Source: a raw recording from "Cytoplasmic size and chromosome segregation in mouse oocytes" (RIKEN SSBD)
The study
The authors artificially halve or double the cytoplasm of mouse oocytes, film controls alongside, and test whether cytoplasmic size affects the acentrosomal spindle (one built without centrosomes) and chromosome segregation in meiosis I.

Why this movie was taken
It is one of a collection of long recordings made to compare oocytes of different cytoplasmic size. Whether this oocyte is halved, doubled or a control was not recorded. Nobody chose it for what it shows, so it may be uneventful. Left panel: confocal fluorescence, maximum projection of 11 planes 4 µm apart. Markers are not named: green (EGFP) is probably spindle microtubules and magenta (mCherry) probably chromosomes, both inferred. Right panel: transmitted light, middle plane only. Field 53 µm, 0.119 µm per pixel. 199 frames about 5.04 min apart, 0 to 998.3 min; the stage at the first frame is not recorded. Twenty frames are missing and black. Whole-field jumps are probably the microscope re-centring. Images are smoothed, with fixed contrast per channel, so a weak channel may show mostly background; bleaching is uncorrected. The projection hides depth.

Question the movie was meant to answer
How do the green and magenta signals change in shape, position and arrangement during meiosis I in this oocyte, and when?

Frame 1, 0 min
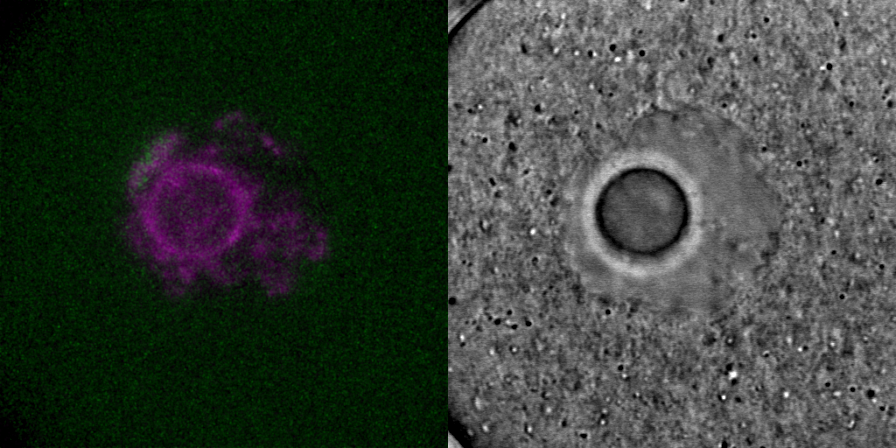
This is a fully grown mouse oocyte at the threshold of meiosis I, its chromatin still gathered around the nucleolus inside the germinal vesicle, the large oocyte nucleus. In transmitted light, the nucleus is a granule-free area about 25 µm across, holding one dense, off-centre nucleolus about 10 µm wide. The presumed chromosome marker rings the nucleolus, as in the surrounded-nucleolus state typical of transcriptionally silent, competent oocytes, and extends into the nucleoplasm as irregular clumps, probably condensing bivalents (paired homologues).

The nuclear outline is uneven and poorly defined in places, so the envelope may be about to break down or has just begun to; a single frame cannot say which. The presumed microtubule marker is mostly diffuse, apart from a faint patch at the nuclear edge nearest the nucleolus, possibly microtubules around an organizing centre. No spindle exists yet.

In other mouse oocytes, breakdown is followed by microtubule growth around the chromosomes from many acentriolar organizing centres, a slow change from ball to bipolar spindle, chromosome alignment, migration to the cortex, and polar body extrusion hours later. The experiment asks whether cytoplasmic volume changes how this spindle is built and how faithfully it segregates chromosomes; this oocyte's size class is unknown.

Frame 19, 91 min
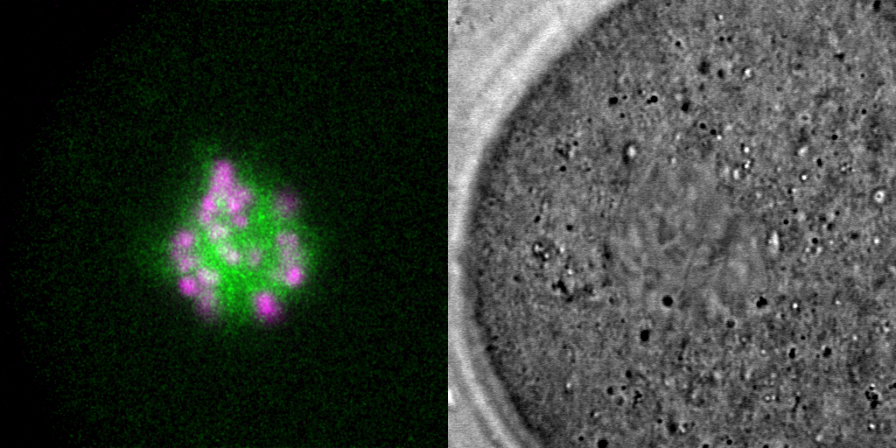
The oocyte has entered prometaphase I and built a microtubule ball around its chromosomes. The nucleus still had a clear outline and an intact nucleolus at 25 min, so the envelope was whole at the start and failed within about 5 min. By 30 min the nucleolus had gone, cytoplasmic granules were encroaching on the nuclear area, and chromatin had collapsed into a compact, brighter ring with outlying strands. This fits rising CDK1 activity dismantling envelope and nucleolus while chromosomes condense.

Microtubules lagged behind by only a few frames: the marker was faint among the chromosomes from 35–45 min and clear by 50 min, with a thin projection running into the cytoplasm, then filled a mass now about 17–20 µm across. Growth amid the chromatin suggests chromosome-driven (Ran-GTP) nucleation, probably with acentriolar organizing centres, though none are resolved.

Meanwhile the clumped chromatin separated into discrete bodies, probably bivalents, many now near the ball's edge. In other mouse oocytes, microtubule forces push chromosomes outward before a belt forms; projection hides depth here. No two-poled axis is evident yet.

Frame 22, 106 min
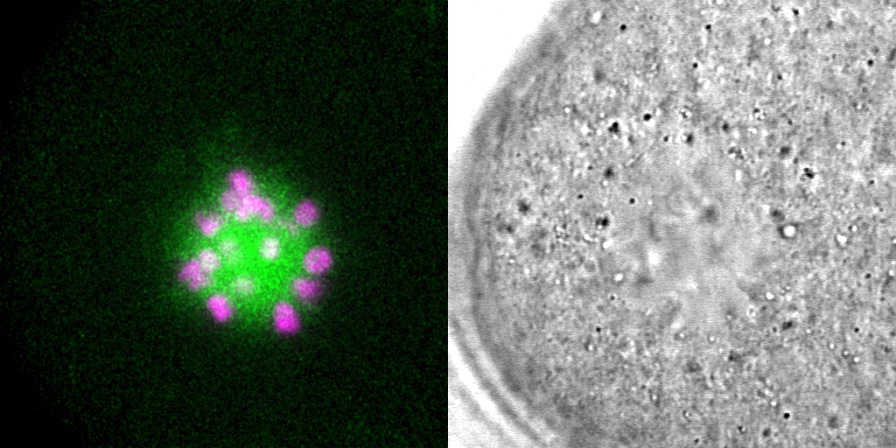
The microtubule ball is filling with microtubules while it sorts the chromosomes outward, and most presumed bivalents now sit as separate, compact bodies around its rim. The marker in the core brightens by roughly 40% between 91 and 106 min, much more than the chromosome marker does, so net polymerization is the likelier cause than a change in depth alone. The chromosome set broadened from about 15 to 18 µm across while its length stayed near 19 µm, so it is now nearly round. The tapering string at one end was still stretched at 101 min and has since shortened into a small cluster, where bivalents remain bunched.

Fewer chromosomes now overlie the rounder, more continuous core. Polar ejection forces from chromosome-bound kinesins probably drive this, as proposed in other mouse oocytes, while continued condensation would make each body more distinct. The few bodies overlying the core may lie on the ball's near or far surface rather than inside.

A ring can also be a forming chromosome belt seen end-on, which this projection cannot exclude. No spindle poles are resolved, and the ball remains in its granule-poor zone without clear migration toward the cortex.

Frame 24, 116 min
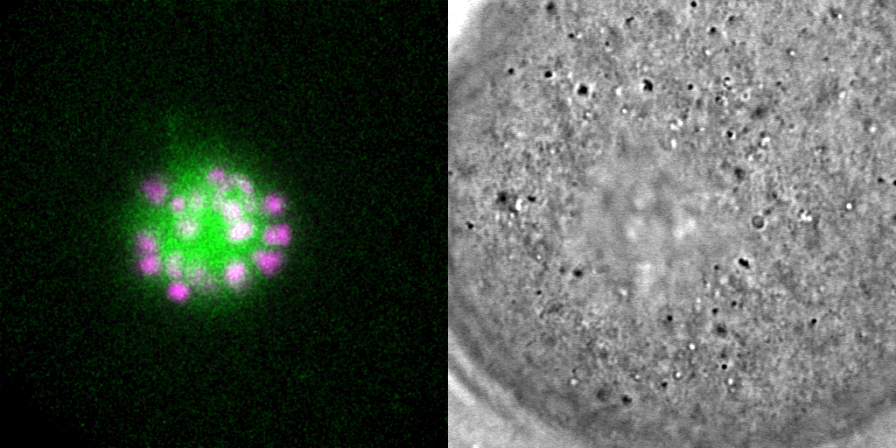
The microtubule ball has broken up the last chromosome bunch, and the presumed bivalents now look scattered over its surface. At 106 min several were still crowded at one end; by 111 min that cluster had moved inward and loosened, and by 116 min roughly 16–18 bodies can be distinguished, approaching the 20 bivalents expected in mouse. The chromosome set shortened from about 19 to 16 µm while staying about 18 µm wide.

More bodies now overlie the core as well as ringing it. This favours a shell around the ball over the end-on belt suggested earlier, although rotation or a shift in focus could also expose different bodies. Chromosome-bound kinesins and microtubule attachments probably move the bivalents along the surface.

The microtubule marker now reaches beyond the chromosomes on the formerly bunched side, where a faint wisp persists, possibly microtubules running into the cytoplasm. It is too weak to call a pole, and no bipolar axis is evident.

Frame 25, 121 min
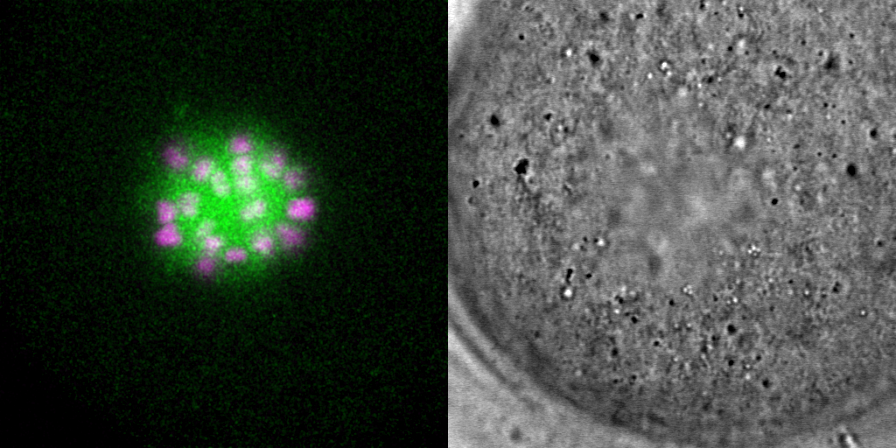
The ball keeps its chromosome shell and spreads the last crowded bivalents along it. Most presumed bivalents can be matched to their positions at 116 min, with residual moves of about 1 µm or less once the whole-field jump is discounted, so the sorting is now local and slow. The clearest change is on the formerly bunched side, where overlapping bodies have separated. About 18–19 can now be distinguished, close to the expected 20. The set remains about 18–19 by 16–17 µm, so its bodies are becoming more evenly spaced without obvious expansion.

This persistence favours a shell over an end-on belt and argues against a large rotation. Microtubule attachments and chromosome-bound kinesins probably still shift individual bivalents. Brightness changes may reflect depth rather than condensation.

The microtubule marker fills the ball more evenly, and its lopsided extension on that side is less marked, though a faint wisp persists. No poles, belt or clear migration toward the cortex has appeared.

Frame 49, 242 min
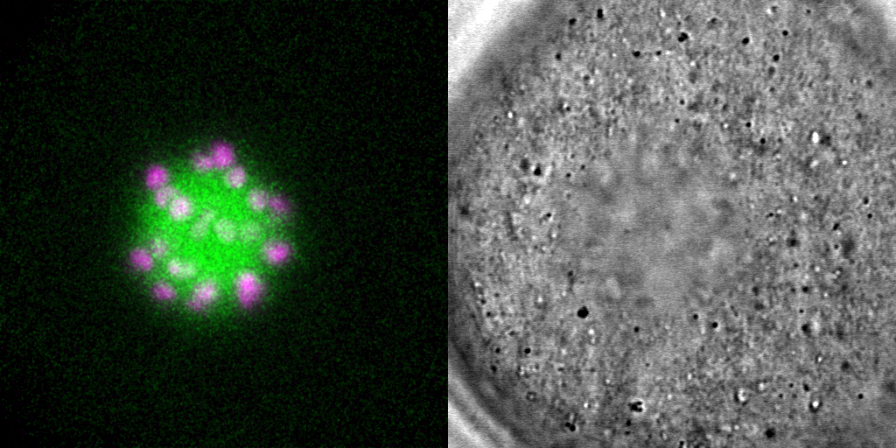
The oocyte is still in the long ball phase of prometaphase I, about 3.5 h after the germinal vesicle broke down, holding its microtubule mass nearly steady without establishing two poles. The marker in the core has changed little since 121 min, while the outer part of the ball brightens by about 15%, so microtubules become more evenly spread instead of steadily denser; bleaching could hide some further polymerization. The ball grows only modestly, from about 19–20 by 18 µm to 20–21 by 19 µm, most of it by about 140–160 min.

The presumed bivalents keep moving around the surface, and most now occupy the rim, jutting past the microtubule mass. Several fainter bodies still overlie the core, again favouring a shell, though an imperfect belt seen nearly end-on remains possible. Bodies also travel between core and rim: a bright one over the core at 141–161 min lies near the rim by 176–187 min, and another, bright over the core at 202–212 min, reaches the rim by 217 min. This suggests individual movement or slow turning of the ball. Chromosome-bound kinesins probably still push outward while attachments remain unstable.

The earlier wisp is gone, so it was not a lasting pole. The ball shows no clear sideways migration toward the cortex, though the oocyte outline has blurred, so its depth may have changed.

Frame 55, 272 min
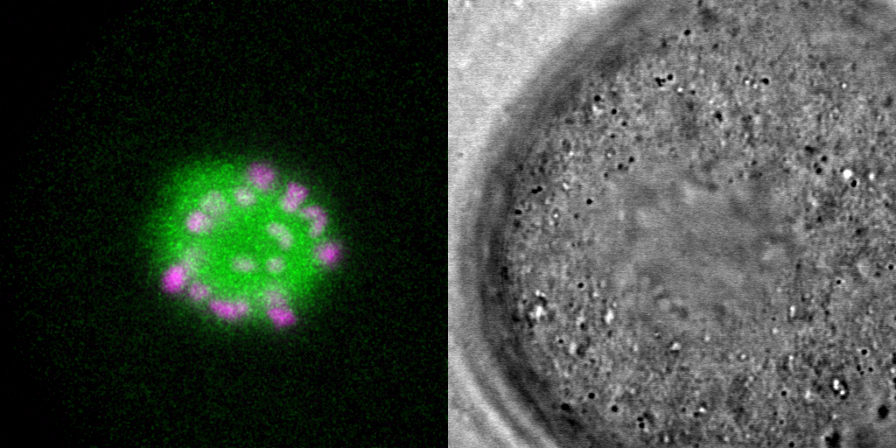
The microtubule ball is losing its symmetry and may be starting to set up a spindle axis, about 4 h after the germinal vesicle broke down. Through 252 min the presumed bivalents still surround it. From about 257 min microtubules begin to bulge past them on one side, and by 262–272 min that side has a broad chromosome-free cap, about 3–5 µm deep at 272 min. The microtubule mass widens from roughly 17 to 20–21 µm.

The bivalents now trace a tilted, imperfect ring offset from the cap, with several bodies still inside it. This could be an early belt seen obliquely, with the cap becoming one pole. In other mouse oocytes, kinesin-5 and sorting of acentriolar organizing centres drive such elongation. Rotation exposing an existing bare region could look similar.

Unlike the earlier wisp, the cap is broad and persists over several frames, but no matching opposite pole is clear. The microtubule signal dims over the centre by 267–272 min, perhaps from redistribution, depth or bleaching. Migration toward the cortex remains unclear.

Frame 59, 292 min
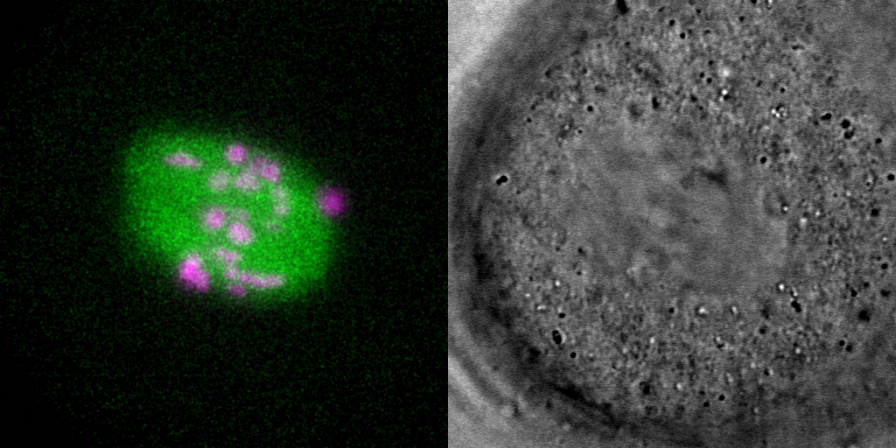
The oocyte is converting its microtubule ball into a bipolar spindle, about 4.4 h after germinal vesicle breakdown. The mass is still nearly round at 277 min, then lengthens from about 20–22 to 26–28 µm by 292 min while narrowing slightly. A second largely chromosome-free end emerges opposite the earlier cap. This supports the cap as a future pole; rotation alone would not explain the lengthening. Both ends remain broad and blunt, as in other acentrosomal spindles. Kinesin-5 sliding of antiparallel microtubules probably drives the change.

Most presumed bivalents leave the shell and gather into a loose band across the middle by 287 min, consistent with an early belt. Congression is incomplete: one lies well inside the original cap, and another sits just outside the microtubules near the newer end. The body in the cap and another at the spindle's edge look drawn out along the long axis, perhaps under tension from opposing kinetochore pulls, although neighbours may overlap. Migration toward the cortex is still not evident.

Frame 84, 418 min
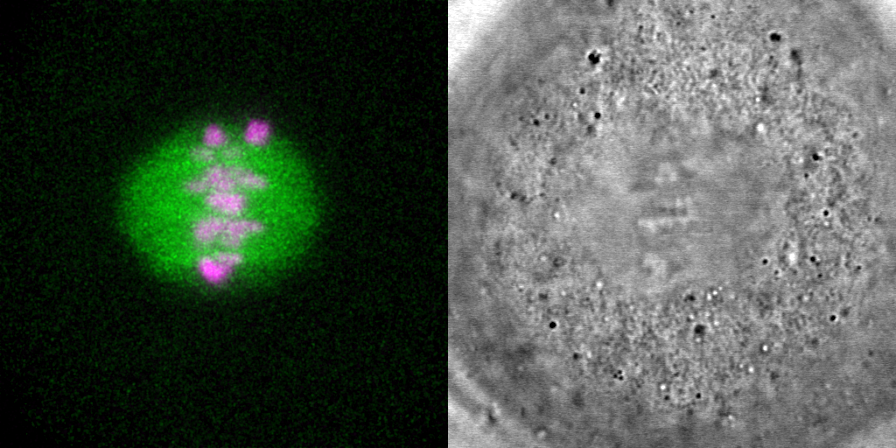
The oocyte is turning its new bipolar spindle into a metaphase-like one, drawing most bivalents toward the equator by about 6.5 h after germinal vesicle breakdown. At 313 min, bivalents still lie toward both ends of the spindle; by 333 min most share a band. Alignment stays dynamic: one bivalent sits off the band at 353 min, and others shift around its edges through 418 min.

Several bivalents now look drawn out along the spindle axis, also visible as parallel bars in transmitted light. This fits homologues being pulled toward opposite poles while cohesin holds them together, though neighbours may overlap. Bright, compact bivalents at the plate margins still jut past the microtubules and may be less securely attached; in other mouse oocytes, inner bivalents stretch before outer ones (PMC12457643).

The spindle stops lengthening, going from about 26–28 to 24 µm long and staying 19–21 µm wide, with broad poles; some apparent shortening may be tilt. Homologues have not separated. The spindle makes no clear sideways approach to the cortex, but the sharply focused, granule-filled disc of cytoplasm around it has shrunk to about 24 µm in radius inside a blurred rim. The focal plane that holds the spindle may therefore lie well off the oocyte's equator, so migration in depth is possible; granules withdrawing from the cortex could look similar.

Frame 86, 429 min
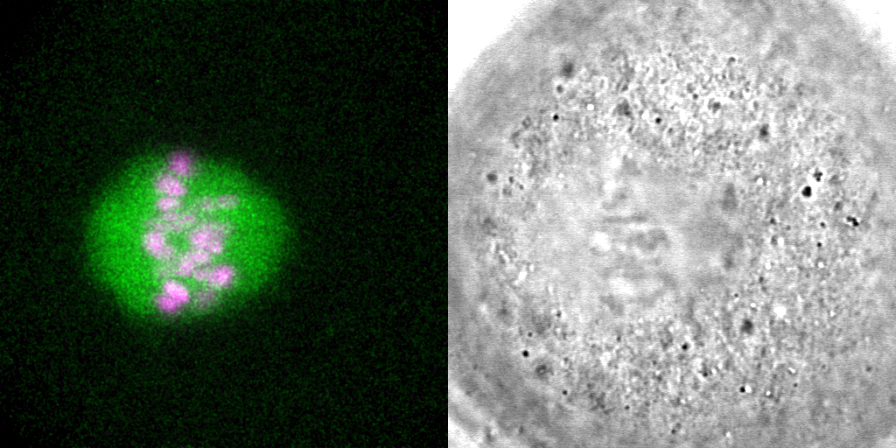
The spindle has probably tilted rather than changed state, showing the chromosome belt obliquely about 6.7 h after germinal vesicle breakdown. Between 418 and 424 min the compact, edge-on band opens into a wider, slanted arrangement, from about 9–10 to 12 µm along the spindle axis, and by 429 min several presumed bivalents outline a small microtubule-filled gap. The spindle itself stays about 24 by 20 µm. The granule pattern around it also changes abruptly, so the whole oocyte may have rolled or shifted in focus.

An open middle suggests that bivalents still sit largely around the spindle's circumference, as in the prometaphase belt of other mouse oocytes. Real loosening of alignment could contribute, since kinetochore attachments are often corrected at this stage. Early homologue separation could also widen the band, but no two clean sets are moving apart, and transmitted light still shows some bars along the axis, consistent with bivalents under tension. Anaphase is therefore not supported yet.

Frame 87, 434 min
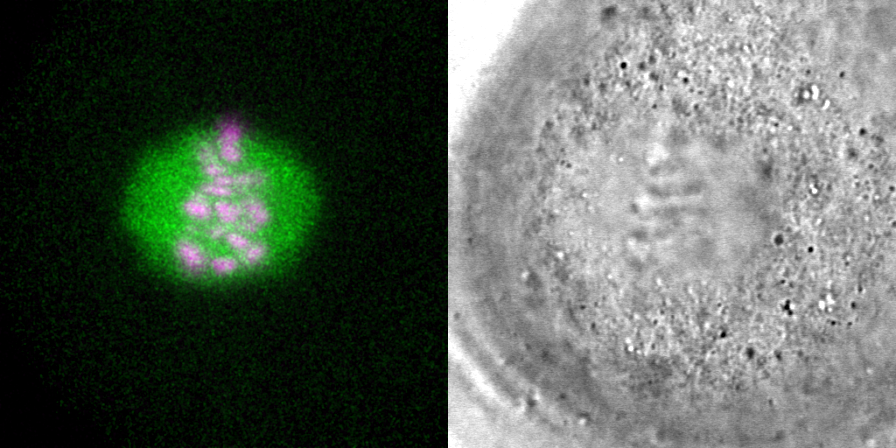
The spindle is probably still turning within the rolling oocyte, exposing another view of its chromosome belt without a change in meiotic stage, about 6.7 h after germinal vesicle breakdown. The granule pattern shifts again, while the microtubule mass stays about 23–24 by 19–20 µm, so the spindle itself has barely changed.

The presumed bivalents form a wedge, narrow at one margin and about 11 µm broad at the other. The small gap at mid-belt is no longer obvious; a different opening now lies near the broad margin, among spaced bodies. This fits bivalents arranged around the spindle's circumference, though individual ones cannot be followed reliably and some may really be shifting along the axis.

Bodies still occupy the centre as well as both sides of the broad end, and transmitted light shows clear parallel bars along the axis. Homologues are therefore probably still joined and under tension, not separating. One body still juts past the microtubules at the narrow margin.

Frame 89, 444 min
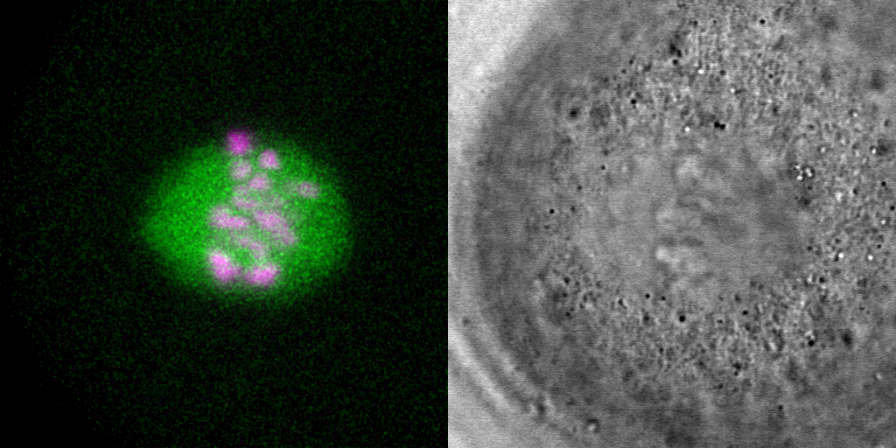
The oocyte still has an unstable metaphase-like spindle with imperfect chromosome alignment, about 6.9 h after germinal vesicle breakdown. By 444 min one presumed bivalent appears isolated about 5 µm from its neighbours, toward one pole. It was not distinct at 439 min, so it may have been pulled poleward while a faulty kinetochore attachment is corrected, or exposed by continued rolling, which the shifting granules suggest.

At the narrow margin, two bodies that overlapped at 434 min are about 3 µm apart at 439 min and 4 µm apart at 444 min. They could be separating homologues, but more likely are neighbouring bivalents moving apart or seen from a new angle. Most bodies remain near the equator and no matching sets move poleward, so anaphase is not supported. The bars in transmitted light are less clear, probably because of focus or tilt.

The spindle stays about 24–25 by 19–20 µm. The end opposite the isolated body looks more tapered, perhaps from pole focusing, though tilt could also produce this.

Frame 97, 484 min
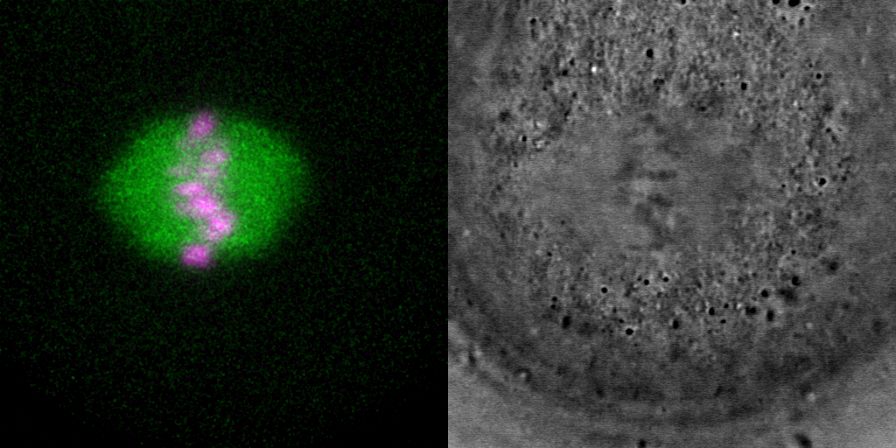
The oocyte is tightening its metaphase-like plate while anaphase remains on hold, about 7.6 h after germinal vesicle breakdown. The belt swings back toward edge-on by 449 min, too abruptly for every bivalent to have realigned, which supports the earlier tilt explanation. It is about 7 µm wide along the spindle axis now, against roughly 13 µm at 444 min.

One presumed bivalent still lies several micrometres poleward at 459 min, elongated along the axis, but none is isolated at 479–484 min. It probably congressed after attachment correction, though overlap could hide it. The two margin bodies that had moved apart close up again by 449 min, so they were not separating homologues.

Axial bars, clearest in transmitted light at 459 min, fit joined homologues under opposing tension. Bivalents at both margins still protrude past the microtubules. The spindle holds at about 25 by 19 µm; both ends now look somewhat tapered, perhaps from pole focusing or the more side-on view. No clear cortical migration is visible.

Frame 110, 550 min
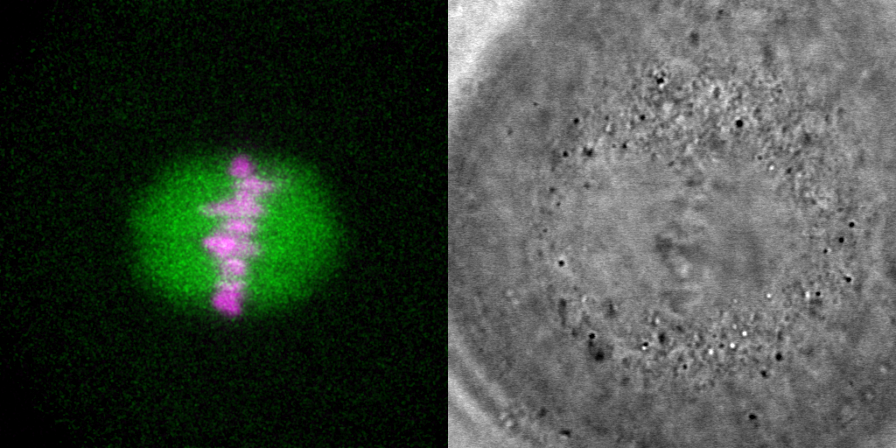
The oocyte is still holding a metaphase-like spindle, about 8.7 h after germinal vesicle breakdown, with its bivalents increasingly stretched between the poles. Several taper toward one or both poles by 539–550 min, as expected if opposing kinetochore fibres pull on homologues still joined by cohesin. The plate remains about 5–8 µm deep along the axis and no sets separate, so anaphase has not begun.

Plate and spindle swing together by about 25–30° by 504–509 min, then return by about 519–524 min, so the whole structure turned or the oocyte rolled. One margin bivalent stands clear of the microtubules at 514 min and is back against the plate edge later, consistent with weaker or still-correcting attachments at the margins.

The spindle remains about 25 by 19–20 µm, but its ends are broad and rounded again, so the tapering at 484 min was not lasting pole focusing. The oocyte edge is in view beyond one pole, but it was already visible there when the spindle first elongated, so this is not evidence of sideways migration. A blurred rim still surrounds the focused cytoplasm, leaving a cortical position in depth possible.

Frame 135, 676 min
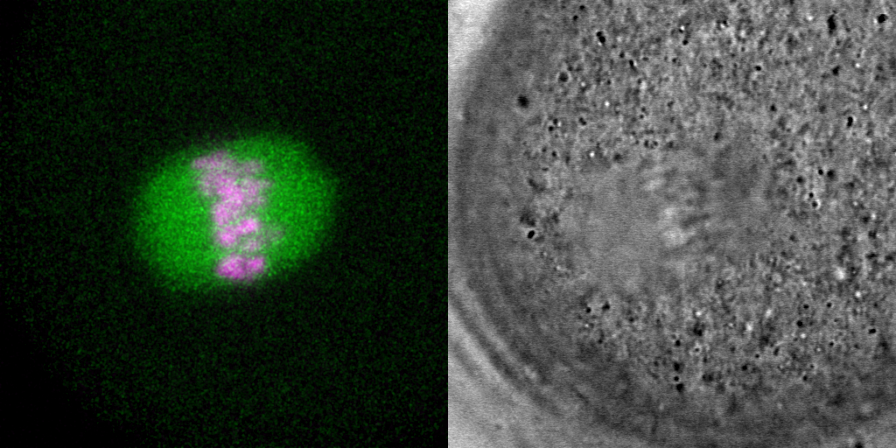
The oocyte is still in a metaphase-like arrest about 10.8 h after germinal vesicle breakdown, but it is drawing its margin bivalents inward and stretching homologues more clearly. The chromosome plate shortens across the spindle from about 19 to 15–16 µm, and bivalents that protruded at both margins now lie mostly within or flush with the microtubules. This probably reflects more secure kinetochore attachment, although tilt could shorten the view. The spindle slims only slightly, by about 1 µm to 18–19 µm, at nearly constant length, so the plate has narrowed more than the spindle around it.

Plate and spindle swing together at 560–615 min, then turn back, so this is rotation. By 655–676 min several bodies look like doublets along the axis, about 2.5 µm apart, and transmitted light again shows axial bars. These fit bi-oriented homologues under tension. The plate broadens to 9–10 µm at its dimmer margin, which could be tilt or the earliest separation, but no clean sets part, so anaphase is unproven.

Neither pole clearly approaches the visible oocyte edge.

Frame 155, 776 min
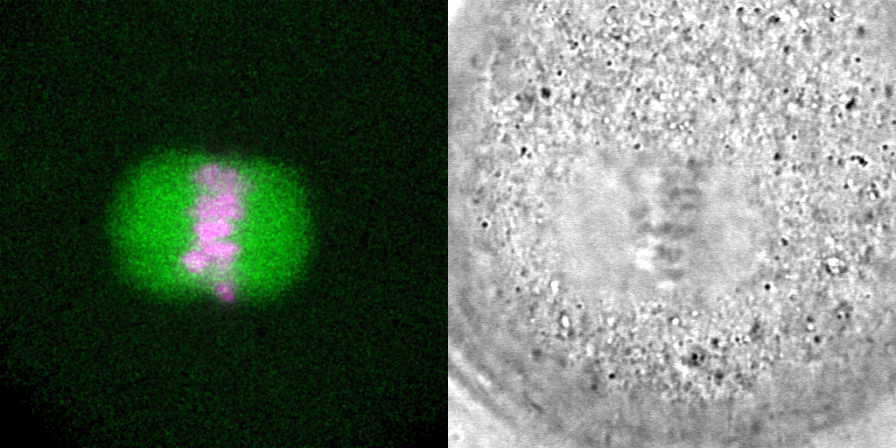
The oocyte is still held in metaphase I, about 12.4 h after germinal vesicle breakdown, and has tightened its plate instead of separating its homologues. At 691 min several faint, elongated bivalents still spread along the axis near one margin. By 741 min most form a band about 6–7 µm deep, against 9–10 µm at the widest margin at 676 min, so the earlier widening was tilt or incomplete alignment, not early anaphase.

From 741 min one compact bivalent sits at or just beyond the microtubule edge. This qualifies the earlier reading that margin bivalents had settled inside; its attachments may be less stable. Transmitted light shows paired axial bars across the plate, consistent with homologues still joined under tension.

The spindle stays about 24 by 18 µm but looks more barrel-shaped, with blunt poles, and shows no clear sideways approach to the cortex. This oocyte is now late: two others in the same collection entered anaphase about 7.5 and 8.7 h after breakdown. Persistent checkpoint signalling could explain the delay, as could imaging or culture stress.

